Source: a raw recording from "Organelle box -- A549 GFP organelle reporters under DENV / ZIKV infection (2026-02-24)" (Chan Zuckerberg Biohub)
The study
Live A549 human lung adenocarcinoma cells, each well carrying one GFP-tagged organelle marker, were imaged in 3D every 6 h on a spinning-disk confocal under dengue virus, Zika virus or no infection (two uninfected wells). The collection allows organelle markers to be compared across these conditions.

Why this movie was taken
It is one of nine dengue fields (well C3) with this marker; it was not chosen for what it shows. Left, grey: GFP-tagged VPS35, a marker for retromer / endosomes, as the archive's maximum projection, which may not span the cells' whole depth. Right, grey: label-free phase, one plane. Four frames, at 0, 6, 12 and 18 h after the first; filming began a few hours after virus was added, dose not given. 0.352 µm per pixel. Fluorescence is reduced in size, with gamma 0.7 and fixed contrast; the brightest parts can saturate. No added correction for bleaching, drift or focus. No channel reports which cells are infected, and the virtual stains are not shown. Cells can move, divide or detach unseen between frames. Fields of one well may overlap and are not independent replicates.

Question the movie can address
Do the VPS35 signal and the cells' appearance in phase change over 18 h in a dengue-exposed well, and if so how?

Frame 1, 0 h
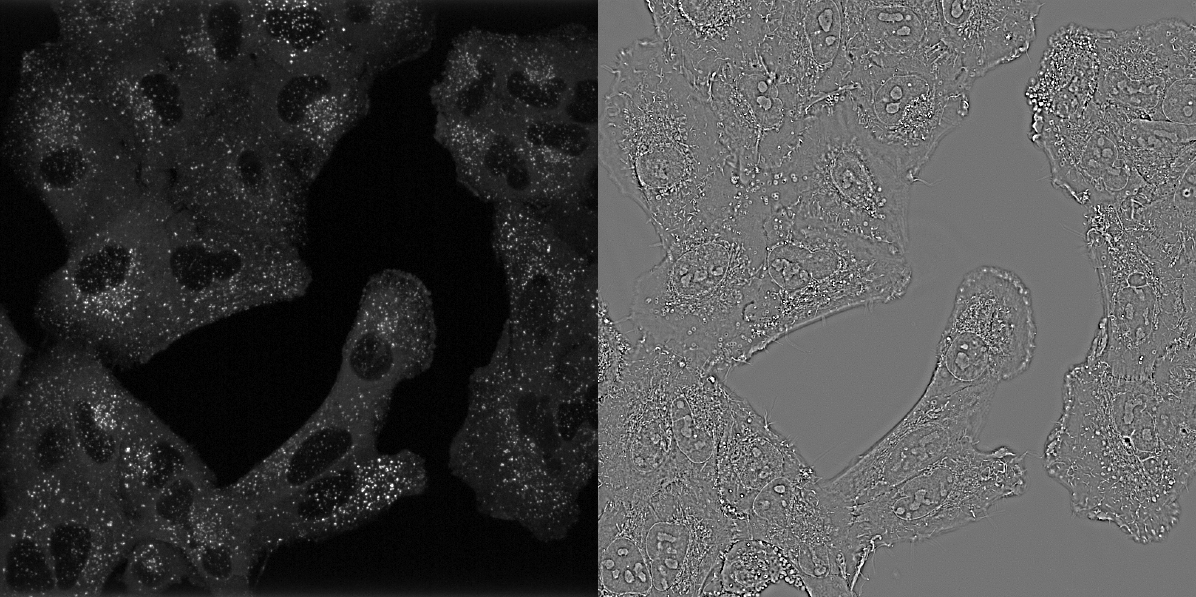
These A549 cells carry GFP on VPS35, the core subunit of retromer, which cycles between the cytosol and endosome membranes. From other work, retromer assembles on early and maturing endosomes and, with sorting nexins and the actin-organising WASH complex, sends receptors back to the Golgi or plasma membrane before they reach lysosomes. Both pools show here: VPS35 fills the cytoplasm as a diffuse haze, is largely excluded from nuclei, and concentrates on hundreds of small endosomal puncta per cell. Many cells gather the brighter puncta beside the nucleus, probably where microtubules converge, while others scatter them toward the periphery; puncta over nuclei probably lie above or below them in the projection.

Dengue enters through endosomes, fuses in response to their acidity, then replicates on remodelled ER, so infection could alter endosome number, size or position. The cells have already met virus for a few hours, making this an early reference rather than an uninfected baseline, and nothing identifies infected cells.

For now most of the epithelium looks healthy: cells lie flat in cohesive islands with open space between them, nucleoli are distinct in phase, and spread margins, including a broad rounded front on one protruding cell, suggest motility. Two cells are exceptions, one at the corner of the right-hand island and one at the lower margin: both are contracted, coarsely granular and edged with beads that are probably blebs or retraction remnants. A few nuclei are already lobed or notched. Local cell stress and irregular nuclei are therefore part of the starting state, while widespread rounding is absent.

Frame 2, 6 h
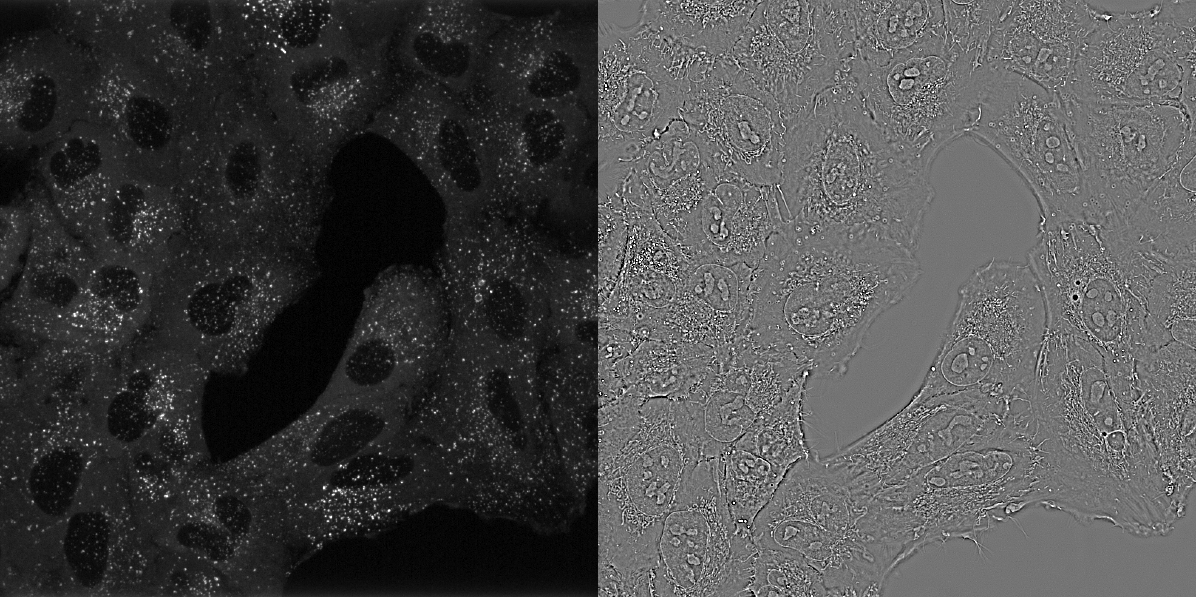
The islands have spread and joined into a nearly continuous sheet, so over these 6 h the cells were still motile and adherent. Open space at the left is largely filled, the broad channel has shrunk to an enclosed gap of about 3,500 µm², and the protruding cell now touches the neighbouring island. Spreading and crawling probably did most of this; division or arrival from outside the field could contribute unseen. Along the gap, ragged margins suggest lamellipodia, while smooth concave ones suggest tension, perhaps from actin cables.

Retromer organisation is broadly preserved: VPS35 still labels many small puncta over a cytosolic haze, and several cells keep juxtanuclear clusters. The cell with the lobed nucleus has puncta concentrated between its nucleus and the gap, possibly reflecting migration polarity. Endosomes are not generally enlarged or dispersed.

One cell right of the gap is an exception. Beside its nucleus VPS35 forms a ring about 2.5 µm across, several times brighter than the cytosol, around a dark, round body in phase; a smaller dark body next to it has uneven, partly ring-like VPS35. Cytosol pushed aside by a droplet would not concentrate VPS35 this way, so retromer is probably on the membrane of a swollen endosome or macropinosome. In other cells, macropinosomes do carry retromer, on the subdomains that bud recycling tubules (PMC8325962). The cell below it has a dark body with little VPS35. This neither demonstrates nor excludes infection.

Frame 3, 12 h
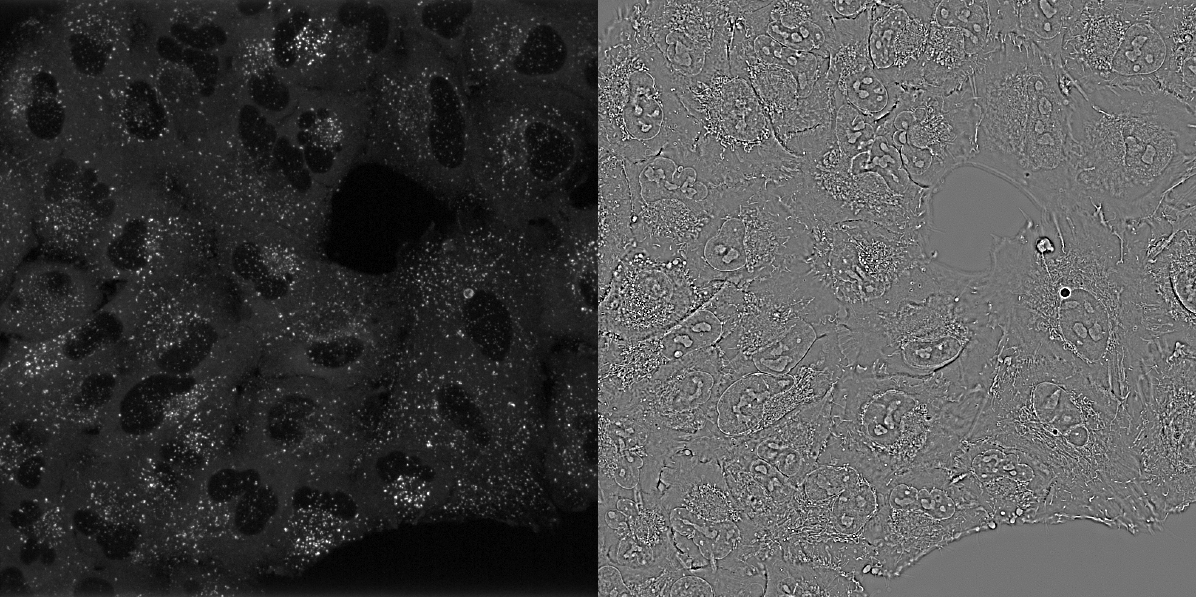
The sheet is still closing its internal gap, which has fallen from about 3,500 to about 1,200 µm²: cells have advanced into its lower-left arm and met, leaving a small rounded pocket beside the upper right cells. The outer free edge below has moved little. Crawling with cell-cell contact is the likely mechanism. Nuclei are more numerous and packed closer, from unseen division or inward movement, and several are bent or lobed, some curving around granular, VPS35-rich cytoplasm. Crowding is one explanation, although neighbouring nuclei can overlap in projection.

Retromer's distribution is largely unchanged. VPS35 remains on small, separate puncta over a similar cytosolic haze, with juxtanuclear clusters in some cells and scattered puncta in others. The VPS35 ring seen at 6 h persists in what is probably the same cell, right of the pocket. Its dark body has grown from about 2 to 3 µm, and the two bodies of 6 h are now one, so they may have fused, although one could have been lost unseen. The ring is still far brighter than the cytosol, which favours retromer on an enlarged endosome or macropinosome. The dark body in the cell below, which has a round VPS35-poor inclusion against its nucleus, carries only faint VPS35.

A granular, beaded cell at the left is contracted, but continued adhesion and gap filling argue against widespread cytopathic damage so far, though not against infection.

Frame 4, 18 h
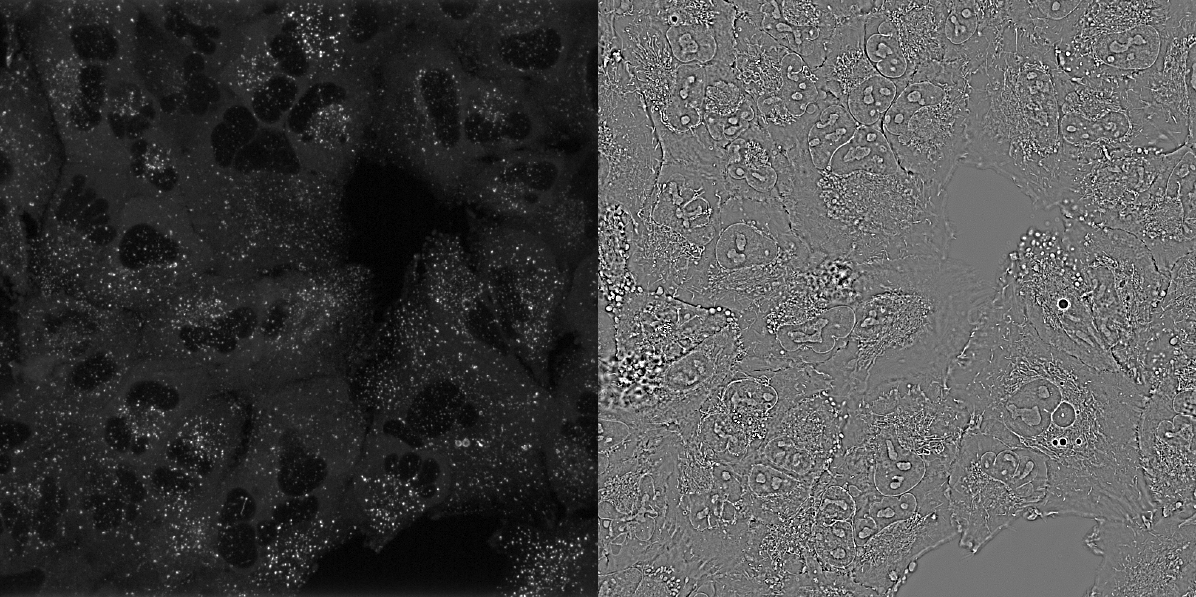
The sheet stopped sealing and its pocket changed shape more than size: it now extends as a cleft between cells that had met, and the cells on its right have drawn back to an oblique, beaded edge, yet the bare area rose only slightly, from about 1,200 to 1,300 µm². Thin, dim VPS35-containing lamellae from the opposite side cover much of the cleft's lower part, so protrusion continues there. Junctional tension outpacing crawling could explain the local retraction, though cells also move freely, and one has entered the open space below, which has shrunk.

Phase shows more beads along cell borders than at 12 h and two coarse granular clumps without matching bright VPS35. These are probably blebs or retraction remnants and dying cells or debris, but most cells remain spread with distinct nucleoli. Similar beaded cells and granular clumps occur in uninfected wells at this time, so they are not a dengue signature.

Retromer still occupies small puncta and juxtanuclear clusters. The cell with the round inclusion against its nucleus now has three dark bodies, and bright VPS35 rings surround two of them. In the cell above, the body that was brightly ringed at 12 h is still about 3 µm across, but its ring is dimmer and patchy, as though retromer were leaving the membrane, although depth could also hide it. Retromer thus seems to gain and lose these compartments individually, without wholesale reorganisation over 18 h.

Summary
VPS35 is the core of retromer, which exchanges between cytosol and endosomes and, from other work, rescues receptors from lysosomal degradation. In these A549 cells it remained a cytosolic haze with many small puncta, juxtanuclear in some cells and scattered in others, throughout the 18 h. The larger change was in the epithelium. Separate islands at 0 h had spread into a nearly continuous sheet by 6 h, and the internal gap shrank from about 3,500 to 1,200 µm² by 12 h, probably by crawling while cells adhered to neighbours. Nuclei became more crowded, through inward movement, unseen division or both. By 18 h the gap had stopped closing: it extended as a cleft where cells had met, with little net change in area, and beaded borders and two coarse granular clumps suggested local retraction and possibly cell death. Two contracted, beaded cells were already present at 0 h. VPS35 rings enclosed dark, round phase bodies from 6 h onward in two neighbouring cells. Most cells remained spread, with distinct nucleoli.

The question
The movie answers partly. The VPS35 haze stayed level and the puncta kept their arrangement. Puncta density per cell area and the bright end of the signal each fell about 16% from 0 to 18 h. Two other fields of this dengue well fell by 16–17% in density and 25–28% in bright signal, against 4–7% and 5–11% in three uninfected fields. This could mean slightly less retromer on membranes, but fields of one well are not replicates, and bleaching, crowding or focus could contribute. The rings are the clearest local change; a search for ringed dark bodies found no convincing ones in those other fields, but it could miss small or faint examples. Phase changes are larger: spreading and gap filling, then the cleft and more beading at 18 h. Uninfected fields also spread, fill gaps, and contain bent or lobed nuclei, beaded cells and granular clumps, so these cannot be credited to dengue. Widespread cytopathic damage is absent, and without an infection marker no cell can be called infected or spared.

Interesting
First, the ringed bodies are probably swollen endosomes or macropinosomes carrying retromer. The rings are several times brighter than the cytosol, so displaced cytosol does not explain them. Lipid droplets have a high refractive index (PMC6027917), whereas these bodies are dark where dense nucleoli are bright, though defocus can invert phase. In one cell two bodies at 6 h became one larger body at 12 h, whose ring had faded by 18 h; in its neighbour, bodies with little VPS35 at 6 and 12 h were followed by brightly ringed ones at 18 h. Fusion and successive gain and loss of retromer would fit. Confidence is moderate for the compartment and low for the sequence; fluid-phase dextran, a neutral-lipid dye and imaging every few minutes would test both.

Second, bent or lobed nuclei are conspicuous at 12 and 18 h, some wrapped around VPS35-rich cytoplasm. Flavivirus replication compartments converge beside the nucleus (PMC10754076) and might press on it, but several nuclei were lobed at 0 h and similar shapes are common in uninfected fields. Crowding or the cell line's own nuclear irregularity is therefore the simpler reading; dsRNA or NS3 staining with 3D nuclear segmentation, in infected and density-matched uninfected cells, would test it.

Third, the gap opens a cleft where cells had met, possibly because contractility overcame adhesion. The local retraction is clear; its mechanism is a guess. Frequent imaging of E-cadherin and myosin, with myosin inhibition and uninfected controls, would test it.

